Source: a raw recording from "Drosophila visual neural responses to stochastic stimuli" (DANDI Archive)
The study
The authors altered ion channel expression in single cell types of the fly motion-detection circuit to ask how the timing of excitatory and inhibitory inputs sets speed tuning. T4 (light edges) and T5 (dark edges) are its direction-selective cells.

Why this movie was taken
It is one of many recordings of T4/T5 responses, collected to compare manipulated flies with controls. By its label this female is a genetic control: slo overexpression transgene with no target cell type. Two-photon imaging (930 nm) of the optic lobe of a living fly; T4 and T5 express GCaMP6f, brighter when calcium rises. Left: fluorescence, fixed contrast. Right: dF/F against each pixel's 25th percentile in this clip, black -31.9%, white +289.0%, dim pixels damped. The session included isolated bars, but stimulus times and identity in this clip are not stored. Horizontal stripes or uniform flicker are probably stray stimulus light. It covers 0 to 59.69 s, the first 780 of 12762 raw frames, 4 averaged per frame (about 0.31 s, taking 13 Hz as correct), so faster changes are blurred. Stored frames appear already motion-corrected, so black margins and jumps may occur; bleaching is uncorrected. Smoothed by 1 px, enlarged 2x; scale not recorded; view may be rotated or mirrored. No structures are labelled.

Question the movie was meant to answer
Does T4/T5 calcium change in this control fly during the visual session, and if so, where and when?

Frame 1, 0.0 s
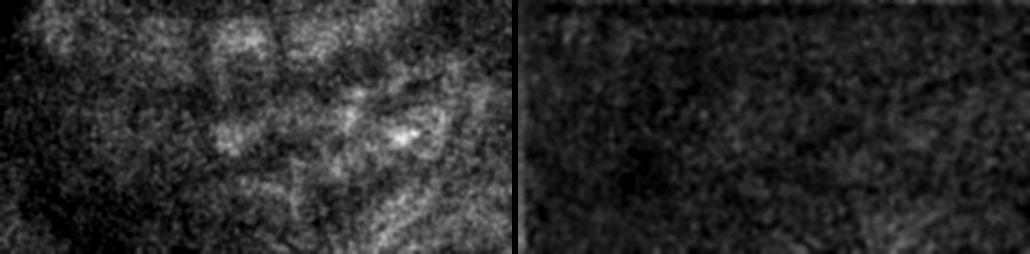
T4 and T5 are the fly's first strongly direction-selective neurons, and here they are probably at or near resting calcium. From other work, T4 dendrites lie in the innermost medulla and T5 dendrites in the first lobula layer. Both send axons to four lobula plate layers, sorted by preferred direction. Each dendrite combines excitatory and inhibitory inputs from neighbouring points in visual space; their relative timing makes an edge moving one way, at a suitable speed, drive the cell best. Depolarization then opens calcium channels, and GCaMP6f reports the calcium that enters.

The wider study shifts that timing by altering channels such as slo, a calcium-activated potassium channel. In this control the slo transgene has no target cell type, so the circuit should work normally, and the clip asks whether and where its T4/T5 cells respond.

The labelled neurites form patches and bands separated by dimmer tissue, yet even the brightest patch sits close to its own baseline in dF/F. That pattern therefore probably reflects neurite density and indicator level more than current firing. The faint rise in one corner, among streaky neurites, is too weak to call a response. Neuropil layers cannot be assigned from this view.

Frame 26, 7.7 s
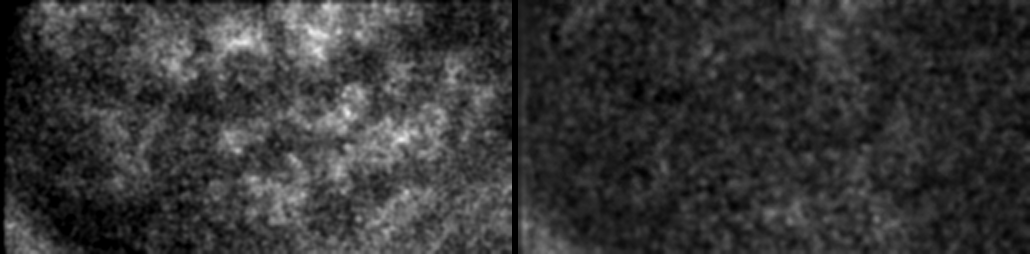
T4/T5 neurites stay near baseline for most of the first 7 s, then several patches brighten together, and a tissue shift explains this at least as well as a calcium response. The corner rise of 0 s first grows, to about 35% dF/F across the streaky neurites at 0.3 s, and is gone by about 1.2 s. Other control flies also start bright and settle within 2 to 3 s, so it probably marks the start of scanning or of the display rather than a local response.

At 7.4 s a patch in the lower neuropil rises, and by 7.7 s another joins beside the bright upper cluster, with a faint, uneven strip between them in dF/F. The tissue at the lower left edge brightens at the same moment.

If this is visual drive, neighbouring T4/T5 cells are depolarizing together as an edge crosses their receptive fields. From other work, the optic lobe maps visual space in order, so one bar can engage a strip of neighbouring columns; whether this strip is one is a guess. The rises are well below the top of the dF/F scale, and the fine pattern of the distant neuropil changes with them, which favours movement, especially at the edge.

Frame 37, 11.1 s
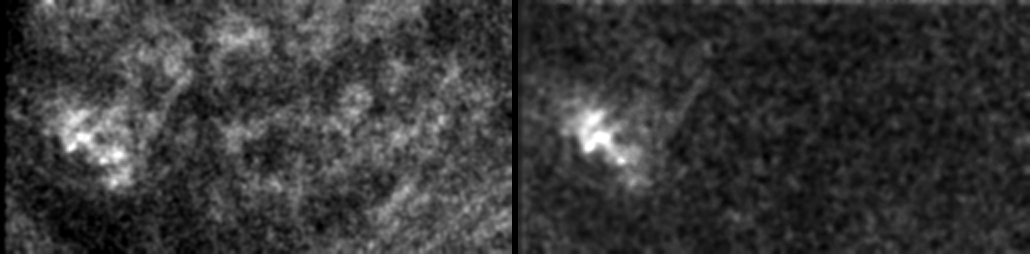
A small group of T4/T5 neurites now shows the clip's first strong calcium response. A strand nearest the outer margin rises first, at 10.8 s, and by 11.1 s a lobed diagonal cluster there and just inward reaches the top of the dF/F scale in places, while most of the neuropil stays flat. Tissue movement is an unlikely main cause, because the neighbouring patches keep their pattern and position.

Such a compact response fits a few neighbouring cells driven together, probably by a bar or edge crossing their shared patch of visual space, with calcium entering through voltage-gated channels. Stimulus times are missing, but four other control flies begin strong responses at 9.8 to 11.7 s of their own clips, as if all followed one schedule, so spontaneous activity is unlikely. The signal could lie in dendrites or axon terminals.

From about 8.3 to 10.5 s the adjoining neurites brighten only weakly. This could be modest drive, but the slow appearance of new texture there, together with brightening at the lower left margin, suggests a focus shift, which may also explain the faint thin process beside the cluster. The upper of the 7.7 s patches is brightest at 8.0 s and both have largely faded by 8.6 s, weakening that case for a response.

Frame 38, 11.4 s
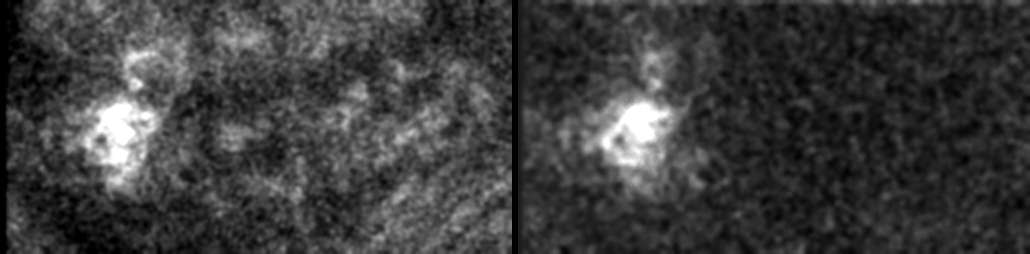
The calcium response grows and shifts within about 0.3 s, as T4/T5 neurites on the inner side of the cluster, away from the tissue margin, become strongly active. They fill a broad patch at the top of the dF/F scale, while the outer lobe that led at 11.1 s has already dropped by about a third. A looped process just above also brightens more modestly, and most of the remaining neuropil stays flat.

A moving edge could produce this by exciting neighbouring cells in turn, because adjacent columns view adjacent points in space; the newly driven neurites load with calcium while the first ones begin to clear it. Different branches of the same few cells could also peak at different times.

The outer lobe's partial loss is within reach of ordinary calcium clearance and GCaMP6f decay. The distant neuropil neither shifts nor changes its pattern at this moment, so movement is a poor explanation for the displacement.

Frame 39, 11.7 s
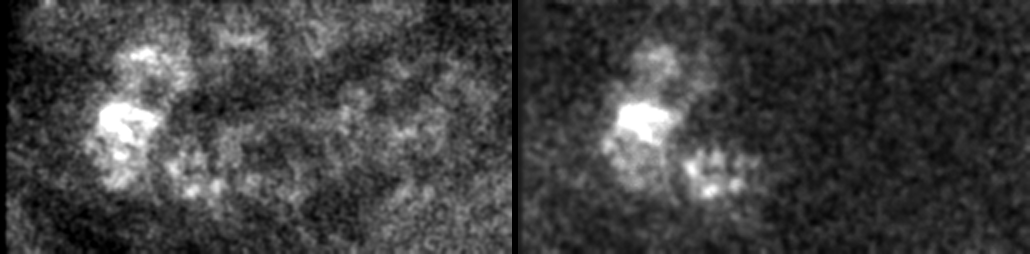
A second group of T4/T5 neurites now joins the response. Several separate bright spots appear deeper in the neuropil, across a narrow dim gap from the first cluster, where there was only a faint rise at 11.4 s. Meanwhile the first cluster's lower half begins to decline, by about a fifth, its upper part stays at the top of the dF/F scale, and the looped region above brightens a little more widely.

Activity has thus led in turn at the outer lobe, the inner cluster and now this deeper group, which strengthens the case for a moving edge recruiting neighbouring columns. Because the deeper group is separate, it could instead be another layer, or another compartment of the same cells, peaking later. Its spots are probably varicosities or fine branch tips, where calcium rises quickly in small volumes.

The lower half's early decline fits calcium clearance once drive there ends. The distant neuropil stays flat in dF/F and in place, so movement explains the new spots poorly.

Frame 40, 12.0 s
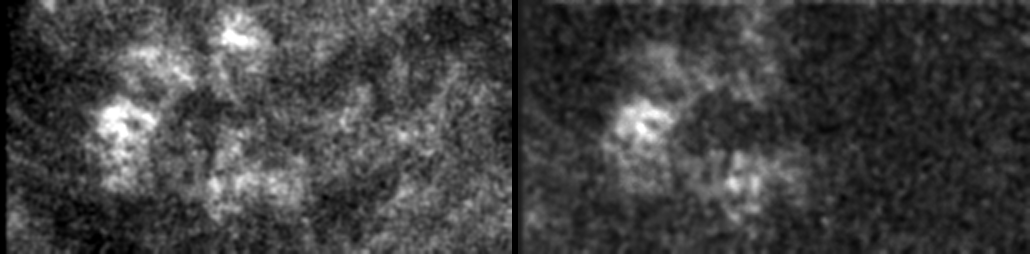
The calcium response now moves further inward along two separate bands of T4/T5 neurites. In the lower group, the spots that appeared at 11.7 s fade while neurites beyond them become active. In the upper neuropil, a weaker rise spreads from the looped region to a patch at about the same depth inward, leaving the tissue between the bands near baseline. The first cluster, meanwhile, drops from the top of the scale to moderate signal, with only small bright spots left.

This parallel advance strengthens the case for a moving edge: columns viewing successive points would be driven in turn, while earlier ones clear calcium. The two bands could be different layers or compartments representing the same strip of visual space, but that is a guess.

The upper patch brightens strongly in fluorescence but only modestly in dF/F, as expected where baseline is already high; a focus shift may also contribute. Movement alone poorly explains the ordered advance, because the distant neuropil remains flat.

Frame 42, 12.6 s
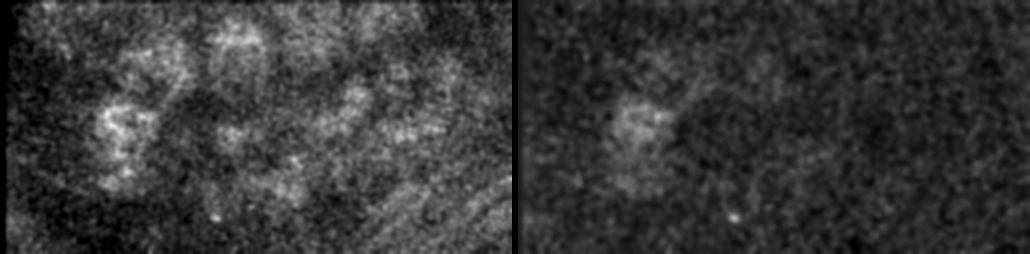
The response is now ending, with T4/T5 calcium falling towards baseline in most of the neurites it had recruited. The lower group makes one last step inward at 12.3 s, when a short diagonal chain of neurites lights up beyond the earlier spots, and the upper patch weakens to a faint arc. By 12.6 s both are nearly flat in dF/F, and the more distant neuropil has not joined in.

The last advance still fits an edge passing across neighbouring columns. Drive then probably stops as the edge leaves their receptive fields or the bar disappears, so calcium channels close and pumps clear the calcium.

The first cluster fades more slowly and now outlasts the groups that followed it, so clearance in simple order of recruitment does not hold. It may have taken in more calcium or still receive drive. Streaky neurites reappear in the far lower neuropil without a dF/F response, so a focus shift may be hastening the lower group's loss. One tiny spot persists there, perhaps a single varicosity.

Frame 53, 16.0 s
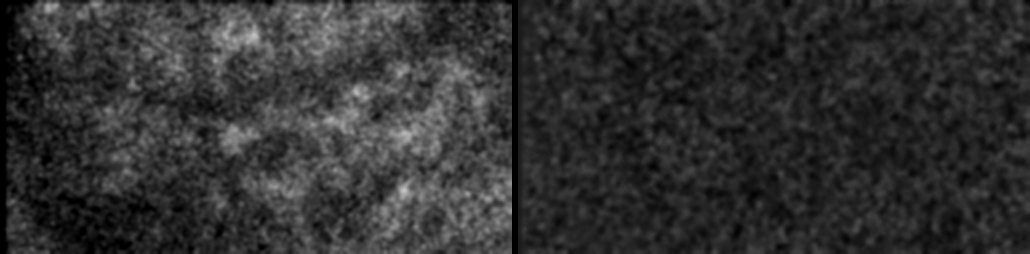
The T4/T5 response finishes here, and the neurites return to near-resting calcium. The first cluster, the last one still active, drops to a few weak strands in dF/F by 13.2 s and is barely above baseline at 13.8 to 14.2 s. It is flat by 14.8 s, and no group responds again through 16.0 s. Voltage-gated channels have probably closed, leaving pumps and exchangers to restore resting calcium.

This cluster took roughly 2.5 s from its 11.4 s peak to fall to near baseline, with a time constant of about 1 s against about 0.4 s in the deeper group, so the indicator alone does not set its pace. Lingering synaptic drive or slow clearance of a large calcium load could explain that tail. The quiet afterwards suggests one discrete episode, as expected from an isolated bar, though stimulus timing remains unknown.

The lone bright spot fades gradually, still weak at 13.2 s and gone by about 13.8 s, as a small calcium-filled varicosity would. The far streaky neurites also blur without a dF/F response, so focus drift may slightly distort the decay.

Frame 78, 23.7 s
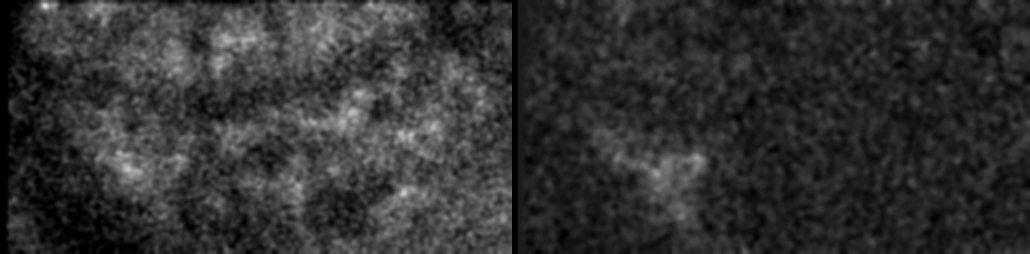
T4/T5 neurites stay near resting calcium for several more seconds, then a second response starts beside the outer margin and is already moving inward. dF/F is flat from 16.0 to 22.8 s, a faint rise appears near the margin at 23.1 s, and at 23.4 s a diagonal patch there reaches about 120%. By 23.7 s that patch has halved and a branched patch just inward leads instead, still trailing a strand toward the outer margin. The distant neuropil stays flat and keeps its pattern, so movement is an unlikely main cause.

The 23.4 s patch lies almost exactly where the 11.1 s lobe responded, so probably the same cells, or their close neighbours, are being driven again and calcium channels are reopening. The 23.7 s patch lies mostly outside the first cluster's bright core, between it and the deeper group, as the next step inward. Return to the same starting place after a long quiet period fits repeated bar presentations. Four other control flies also begin responding between 22.8 and 24.0 s, which makes spontaneous activity unlikely. The weaker signal could mean a less preferred stimulus.

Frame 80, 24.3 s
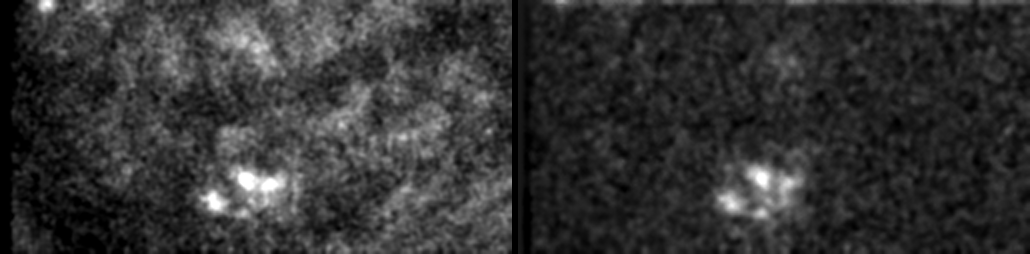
T4/T5 activity moves deeper into the neuropil, repeating the inward direction of the 11 s episode. The moderately active patch falls to about a third of its peak by 24.0 s and near baseline by 24.3 s, just as a compact spot on its inner side reaches the top of the dF/F scale at 24.0 s, with a weaker one beyond it. By 24.3 s the first spot has dimmed, the second has become strong, and further spots have appeared inward. A faint rise also begins in the upper neuropil, as in the earlier episode's parallel band.

This repeat strengthens the case for an edge driving neighbouring columns in turn, probably through calcium entry into varicosities or fine branch tips, though one set of cells with compartments peaking at different times is still possible. The outer patch clears faster than the first cluster did earlier, perhaps because its load was smaller. The tissue also shifts slightly, so a focus change could exaggerate that loss, but the mostly flat distant neuropil argues against movement creating the spots.

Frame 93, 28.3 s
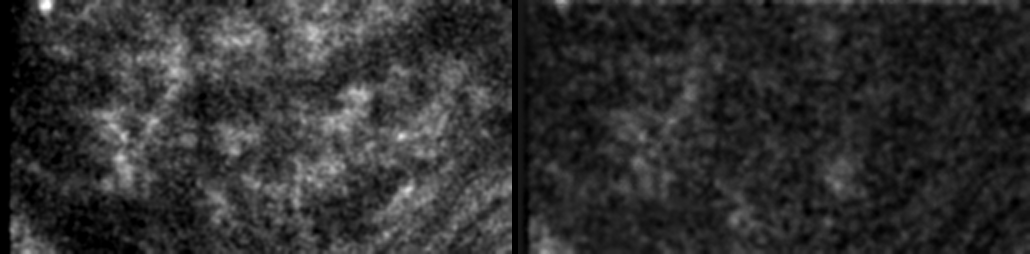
The second T4/T5 episode ends quickly, with the deeper neurites falling from near the top of the dF/F scale at 24.3 s to a faint residue by 24.9 s and to near baseline by 25.5 s. Such a steep fall suggests that drive was brief and that small varicosities or branch tips cleared their calcium fast, unlike the first cluster's slow tail at 11 to 14 s. A focus shift may have sharpened it. The upper rise also vanishes, so a second parallel band is not supported this time.

The neuropil then stays quiet until one small spot in the distant neuropil brightens modestly from 27.1 s, is strongest at 27.4 s and has faded by 28.3 s, too weak and isolated to call a response. By 28.3 s branched neurites in the left neuropil, a separate deeper patch and the lower margin all rise weakly. Because streaky texture sharpens as well, tissue movement or focus change probably explains much of this, though weak drive to the branched neurites remains possible. Similar margin brightening at 7.7 s further weakens that earlier case for a response.

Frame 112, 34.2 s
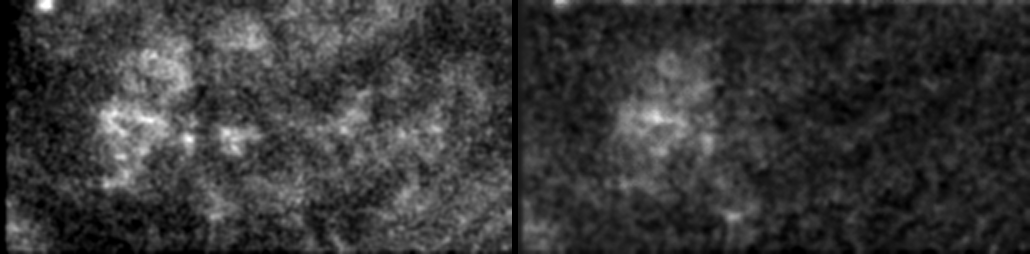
A third T4/T5 response begins, and this one starts deep and moves outward. At 33.5 s a compact patch of inner neuropil rises to about 45% dF/F, and at 33.8 s it jumps to about 180%, with a weaker rise above it. By 34.2 s it has dimmed again, while a small spot just outward of it and then the left cluster brighten, and the looped region stays modestly raised.

This order is opposite to the first two episodes. Fixed delays between compartments of the same cells would not reverse, so neighbouring columns recruited in turn, probably by an edge moving the other way, fit better. The starting patch stayed near baseline in both inward episodes, so it may belong to another T4/T5 subtype. Four other control flies also begin responding between 32.9 and 34.2 s, which favours a visual cause.

Before this, the weak rise in the branched neurites lasts to about 29.5 s, sinks by 31.1 s, and returns with the looped region from 31.7 s. It largely goes with brightening of the lower left margin, so focus change is a likelier cause than a slow synaptic ramp, though weak drive is not excluded. A small lower spot remains ambiguous.

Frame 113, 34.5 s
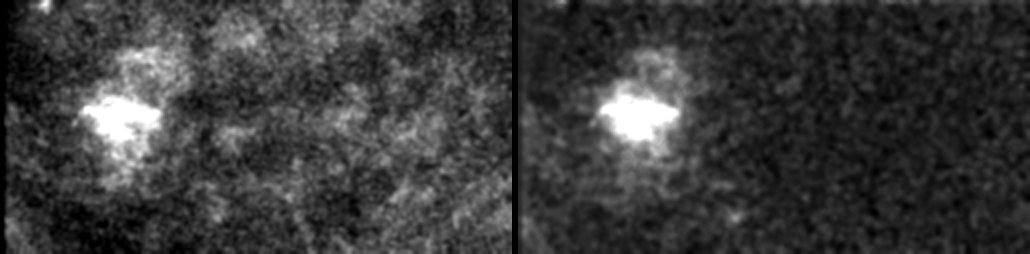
The outward-moving response now reaches the left T4/T5 neurites and drives them strongly. The branched cluster goes from a moderate rise at 34.2 s to the top of the dF/F scale across a broad, compact patch at 34.5 s, spanning most of its width, as the inner patch that led at 33.8 s falls to near baseline. The looped region stays only modestly raised.

Such a jump suggests that an edge arrived at these cells' own points in visual space, depolarizing a few neighbours enough to open many more voltage-gated calcium channels. A weak build-up is not needed to explain it, because the drive had come from the deeper side within the preceding second.

Most of this patch was also active in the 11 s episode, which supports repeated drive to the same columns, now from the opposite direction. The small inner spot dims as the cluster lights up, as expected of an intermediate step. Texture elsewhere shifts, suggesting some focus change, but the flat distant neuropil makes movement a poor explanation for this gain.

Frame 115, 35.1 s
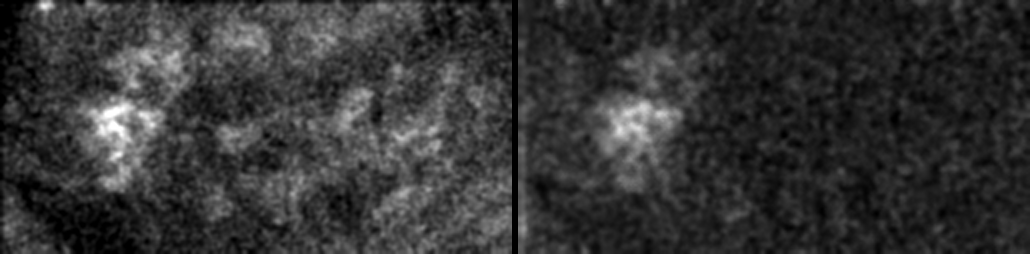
The T4/T5 response takes its last step outward and then passes its peak. At 34.8 s a strand nearest the outer margin is at its brightest, while the broad saturated patch in the cluster shrinks to a narrow band with a compact core beneath it. By 35.1 s the branched neurites show only moderate dF/F, and both the strand and the looped region have weakened. Strong drive has probably ended, so calcium channels close and clearance dominates.

The cluster's fall to roughly half its peak within about 0.6 s resembles its initial drop after 11.4 s, so a slow tail could still follow.

Unlike in both inward episodes, no deeper group follows the cluster, because here the deep neurites led at 33.8 s. They also lay beside, rather than in, the deep spots of the inward episodes. Partly different neurites at a similar depth thus respond to each direction, which fits separate cells, perhaps different T4/T5 subtypes, better than compartments of one set. A focus shift may exaggerate the narrowing at 34.8 s. The small lower spot fades as well, and remains ambiguous.

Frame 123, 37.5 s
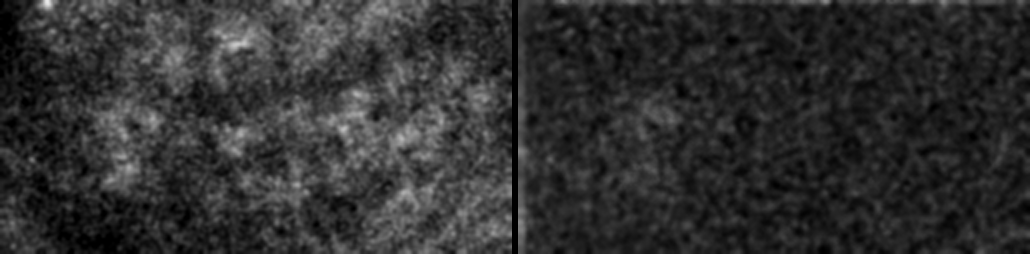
The third T4/T5 response now ends with the slow tail that seemed possible at 35.1 s. The left cluster is still moderately active at 35.4 s, clearly weaker by 36.0 s and faint by 36.6 s. By 37.5 s it is almost at baseline in dF/F, with only a slight residue on its inner side. The looped region fades earlier, consistent with its smaller rise.

The cluster thus takes about 3 s to fall from its 34.5 s peak, much like the roughly 2.5 s after the 11 s episode. Both followed broad, strong responses, whereas the weaker outer patch of the second episode and the inner patch that led this one cleared within about 0.6 s. Pumps and exchangers may need longer to remove a large load, or weak synaptic drive may persist.

The deeper neurites do not light up again, as expected if the edge has already passed outward over them. This episode therefore ends as a completed outward sweep, from the inner patch through the cluster to the outer margin, opposite to the first two. Texture shifts elsewhere without a dF/F rise, so focus drift may slightly distort the decay.

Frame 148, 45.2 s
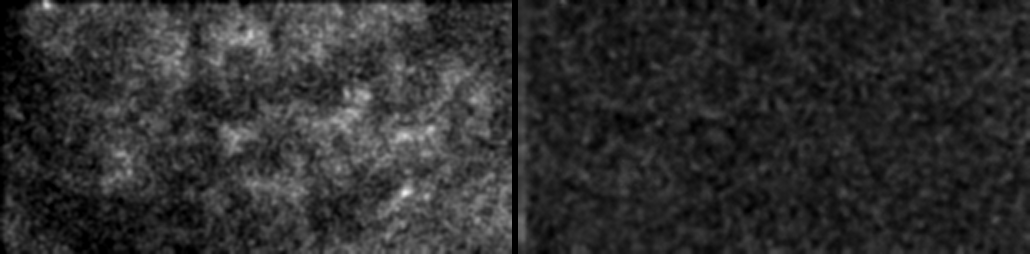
T4/T5 neurites return to resting calcium and stay there, with no new response through 45.2 s. The slight residue on the inner side of the left cluster is essentially gone by 38.8 s, so clearance after the third response is nearly complete within about 4 s of its peak. dF/F then stays flat in the looped region and the deeper neurites, without even a brief event. Only the lower tip of the left cluster stays about 40% above its baseline, steady rather than decaying, which fits a small focus offset better than trapped calcium.

Silence after each episode fits cells that probably rest below the threshold for strong calcium entry and need a suitable edge at their own point in visual space. The fly may be seeing no bar now, or bars elsewhere or moving in other directions; the quiet cannot tell these apart.

A small spot sharpens in the distant lower neuropil at 45.2 s without a clear dF/F rise, so focus drift is likelier than local activity.

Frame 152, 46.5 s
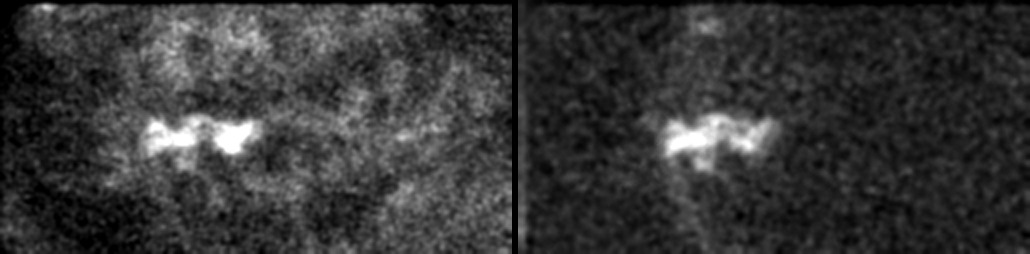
Calcium activity sweeps outward through the T4/T5 neurites again, from deeper neuropil toward the outer margin, as in the third episode and opposite to the first two. After near-baseline calcium at 45.5 s, a small spot with a short strand lights up at 45.8 s. By 46.2 s the neurites just outward reach the top of the dF/F scale, with an arched branch beginning to rise. By 46.5 s a patch beyond the arch leads, while the 46.2 s patch has weakened and the innermost strand has faded.

The 46.2 s patch largely coincides with the inner patch that led at 33.8 s, and it stayed near baseline in both inward episodes. This direction-specific recruitment is hard to explain by fixed delays between compartments of the same cells, so it favours neighbouring columns driven in turn, probably by an edge moving the opposite way. T4/T5 subtypes with the opposite preferred direction, whose axons end in a different lobula plate layer [PMC5582866], may be responding.

A faint strip of raised dF/F above and below the bright neurites shifts outward too, perhaps marking weakly driven columns along the same bar. The flat distant neuropil makes movement an unlikely cause.

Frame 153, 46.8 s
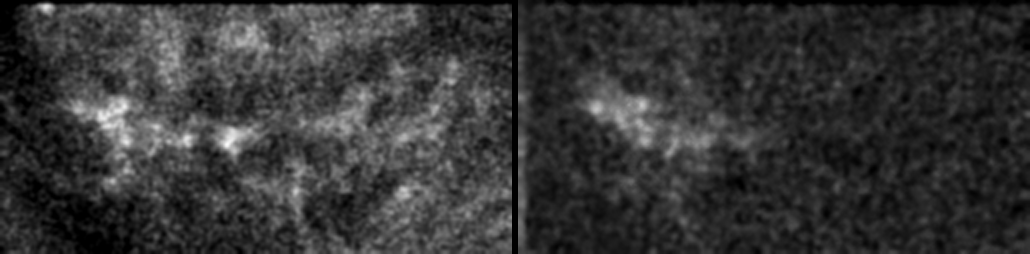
The T4/T5 activity takes another step outward and weakens, so the outward sweep continues but is now fading. Neurites nearer the outer margin, almost flat at 46.5 s, form a diagonal, moderately active patch at 46.8 s. The patch that led at 46.5 s, the arch and the inner neurites keep only weaker dF/F.

Four successive positions fit an edge driving neighbouring columns in turn. The outermost cells may receive weaker drive, or their calcium may still be rising or already be past its peak between samples. Most of the new patch lies within the left cluster of the 34 s episode, so similar columns are reached from both directions.

The drop from the top of the scale to about 100% within about 0.3 s is fast, but similar to the clearance of other small active patches, and the distant neuropil keeps its position and pattern here, so a focus shift is not needed. Simple sideways movement is unlikely, because a remnant of the inner bright patch stays in place. The faint strip is weaker but still present, and a little further outward, which adds some support to its reading as a bar.

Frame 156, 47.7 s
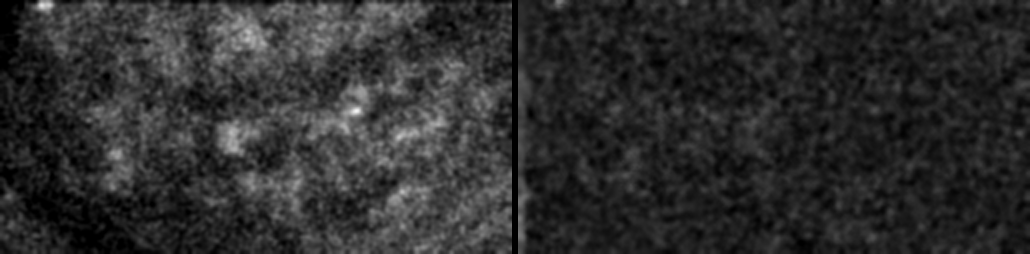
The outward sweep ends as the last active T4/T5 neurites, those nearest the outer margin, return to near-resting calcium. By 47.1 s the diagonal patch has lost most of its inner part, leaving a compact spot at its outer end with a weak strand; by 47.4 s only a faint trace remains, and at 47.7 s dF/F is flat. This inner-to-outer order of loss extends the reversed sequence and fits an edge leaving the last columns' receptive fields, with clearance following as drive stops.

The whole episode lasted only about 2 s, without the slow tail seen after 11 and 34 s. Because the 46.2 s patch also reached the top of the scale yet cleared fast, peak calcium alone does not predict a tail, as I suggested at 37.5 s; longer drive is now a likelier cause. Focus change may still hasten the apparent loss: a deeper spot sharpens in raw fluorescence at 47.7 s without a dF/F response.

